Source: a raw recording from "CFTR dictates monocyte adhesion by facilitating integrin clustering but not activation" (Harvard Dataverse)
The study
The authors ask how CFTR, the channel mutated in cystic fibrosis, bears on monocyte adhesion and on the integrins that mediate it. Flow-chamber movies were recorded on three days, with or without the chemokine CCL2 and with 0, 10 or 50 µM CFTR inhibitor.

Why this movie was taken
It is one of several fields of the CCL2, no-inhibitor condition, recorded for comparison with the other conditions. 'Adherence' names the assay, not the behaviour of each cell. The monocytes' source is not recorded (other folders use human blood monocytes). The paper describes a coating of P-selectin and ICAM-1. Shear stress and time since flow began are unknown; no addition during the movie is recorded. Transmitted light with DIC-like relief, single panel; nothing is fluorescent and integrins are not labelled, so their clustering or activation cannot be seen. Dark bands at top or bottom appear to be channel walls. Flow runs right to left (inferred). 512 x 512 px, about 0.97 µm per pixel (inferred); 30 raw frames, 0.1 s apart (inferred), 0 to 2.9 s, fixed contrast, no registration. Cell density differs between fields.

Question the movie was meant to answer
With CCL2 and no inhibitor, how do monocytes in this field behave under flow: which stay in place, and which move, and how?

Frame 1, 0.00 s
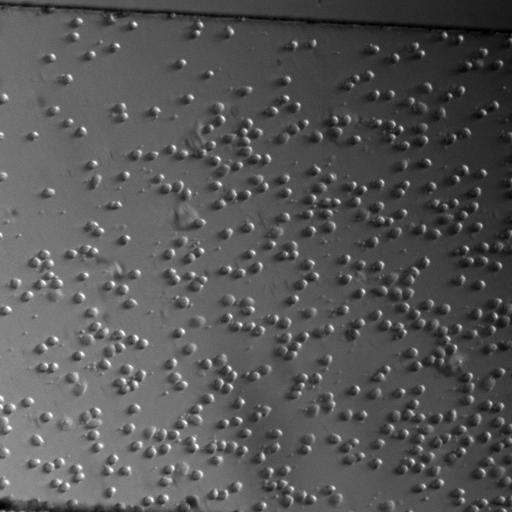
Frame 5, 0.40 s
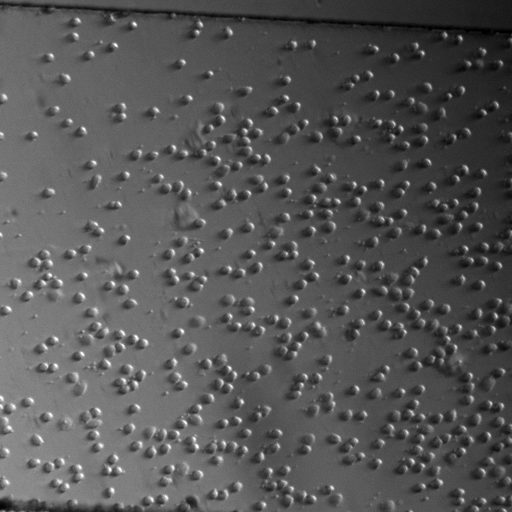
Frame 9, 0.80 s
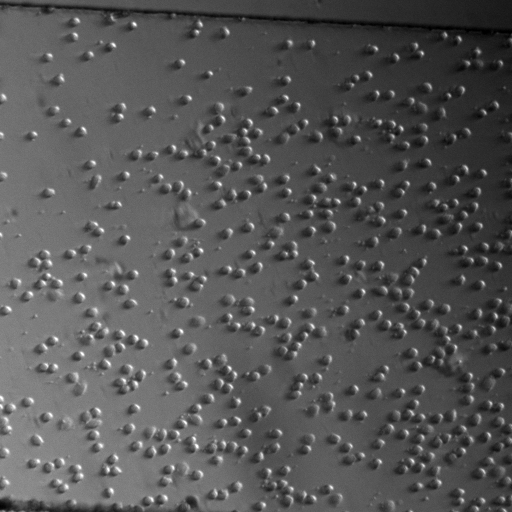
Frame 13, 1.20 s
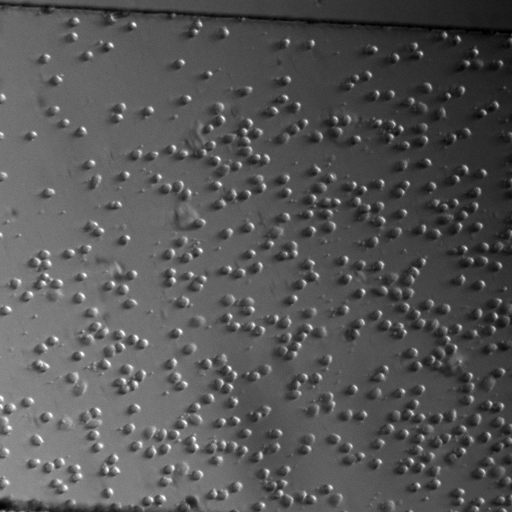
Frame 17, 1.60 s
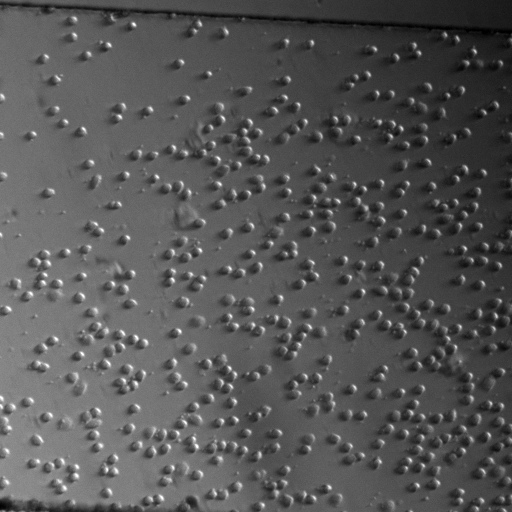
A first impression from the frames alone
Rolling is concentrated along one side wall, where shear would be expected to be lower. Seen: the notes count about six in ten cells moving near the upper wall, against one in seven elsewhere. Cells are also sparser there, and the region by the lower wall is not equally mobile. Known: in a rectangular channel, wall shear falls close to a side wall, so cells there should be easier to hold. Inference: shear alone is an unlikely cause. A local deficit of ICAM-1 or CCL2 relative to P-selectin, or later arrival of those cells, would give rolling without arrest and also lower accumulation. If so, the arrested fraction depends on where the field lies, which could bias comparisons between inhibitor doses.

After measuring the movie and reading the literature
Rolling cells form patches, not a wall rule
In this field 18 of 27 monocytes next to the upper channel wall were still rolling while 337 of 398 others had stopped, but none of three other fields showed this at the upper wall, so it is better described as patchy arrest than as an effect of that wall.

Is rolling, rather than arrest, a property of the strip beneath the upper channel wall? Not as a rule. None of three other CCL2 fields repeats it (2/13, 0/19 and 0/6 cells rolling there), and in the main field, allowing for clumping and a choice of two walls, the excess has p = 0.12.

The count itself is sound. Within about 39 um of the wall 13 of 18 cells move, and within 60 px 18 of 27 against 61 of 398 elsewhere. It holds at 17-21 of 27 over all cut-offs tried, and the field is steady to 0.2 px. The frames are raw, so no projection or averaging made it, but 3 s of one view limits what it means. The reader's claim of a quiet lower wall fits only in part: 14 of 32 cells roll in the last 40 px, but the excess fades in a wider strip and rests partly on short tracks.

In field 6 the rolling strip is at the opposite wall, 16 of 16 cells, either-wall p = 0.011; fields 9 and 3 have no clear one. So arrest looks patchy, with a patch against a wall in two of four fields. Sparse cells roll more often in all four, but density is not the whole story in two: in field 8, 15/19 sparse strip cells roll against 10/41 in the interior; in field 6, 15/15 at the lower wall, 31/64 in the interior and only 2/10 at the upper wall. Those comparisons do not correct for clumping. A flow-lane pattern survives density adjustment in fields 8 and 6 but not in 9 or 3, and field 9 is ordered across the flow instead.

The cause is untested. Uneven CCL2 or ICAM-1, as the reader proposed, fits, as does capture of rollers by arrested neighbours. Nearly all cells roll in the two fields without CCL2, 57/61 and 90/94, so the rolling strips resemble that condition; resemblance does not show missing chemokine. Arrest still under way fits four stops and one start. Rolling speed does not vary detectably with wall distance, which neither shows nor excludes a shear difference.

On bias: the arrested share runs from 69% to 92% in four CCL2 fields and 4-7% in two without, so position could hardly make the CCL2 contrast. Inhibitor doses were not tested. The paper could not be read. The nearest paper opened concerns white cells gathering at sidewalls in blood (PMC2740820); a rolling-against-arrest map is all that is left as new, and it is a modest technical point.

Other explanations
1. Cells still arriving or still arresting near the wall (about 15%). For: sparse strip, 4 stops against 1 start in 2.9 s. Against: too few events; time since flow began unknown. Needs the earlier minutes of the run, not available.
2. Side-wall shear (about 10%). Textbook flow gives lower shear there. Mover speed shows no dependence on wall distance: CCL2 rho -0.12, p = 0.13; no-CCL2 rho -0.06, p = 0.46. Weak evidence against, since rolling speed is a poor gauge and channel height is unknown. No free-flowing cells usable as tracers. Beads would be needed.
3. Other causes such as unequal cell subsets or surface damage (about 10%, untested).
As to location, not cause: chance placement of a rolling patch at a wall is not excluded in the main field (p = 0.12); it is less likely in field 6 (p = 0.011).
4. Artefact (under 3%). Raw single-plane frames; no projection or averaging. Jitter at most 0.2 px; neighbours stay put by eye. Excerpting does limit it: 3 s cannot tell slow rolling from brief release, and the lower wall leaves the frame.

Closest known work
Nearest opened: PMC2740820 (passages). White cells gather at the sidewalls of shallow PDMS microchannels. Same: lateral position in a rectangular channel matters. Differs: whole blood, red cells drive it, and cells are enriched at walls, whereas here the strip is sparse and the measure is rolling against arrest. Left as new: only a within-field map of rolling against arrest with CCL2, unequal between fields.
PMC5663538 (passages): selectin rolling persistence depends on selectin concentration and shear. Same: coating governs rolling. Differs: no map across the width in the passages read.
PMC13685610 (passages): integrin clustering, cites the authors' own monocyte work; no position result in the passages read.
PMC4968475 (not opened; abstract): computed forces on spheres in channel flow.
Capture of rollers by adherent cells is recalled from the literature; searches 22, 26 and 32 did not return its primary paper, so it is a lead only.

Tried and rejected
Drift: rejected. Upper wall as a rule: rejected, 0 of 3 other fields. Lower wall as a rule: not supported, 16/16, 16/50, 3/20, 0/33. Crowding as sole cause: not enough in fields 8 and 6. Flow-lane order as general: 2 of 4 fields after density adjustment. Wall-dependent speed: none found. Free-flowing cells as flow tracers: no usable set. Whole-frame registration gave a false 10.9 px shift in no-CCL2 field 10; the wall region showed none at sampled frames.

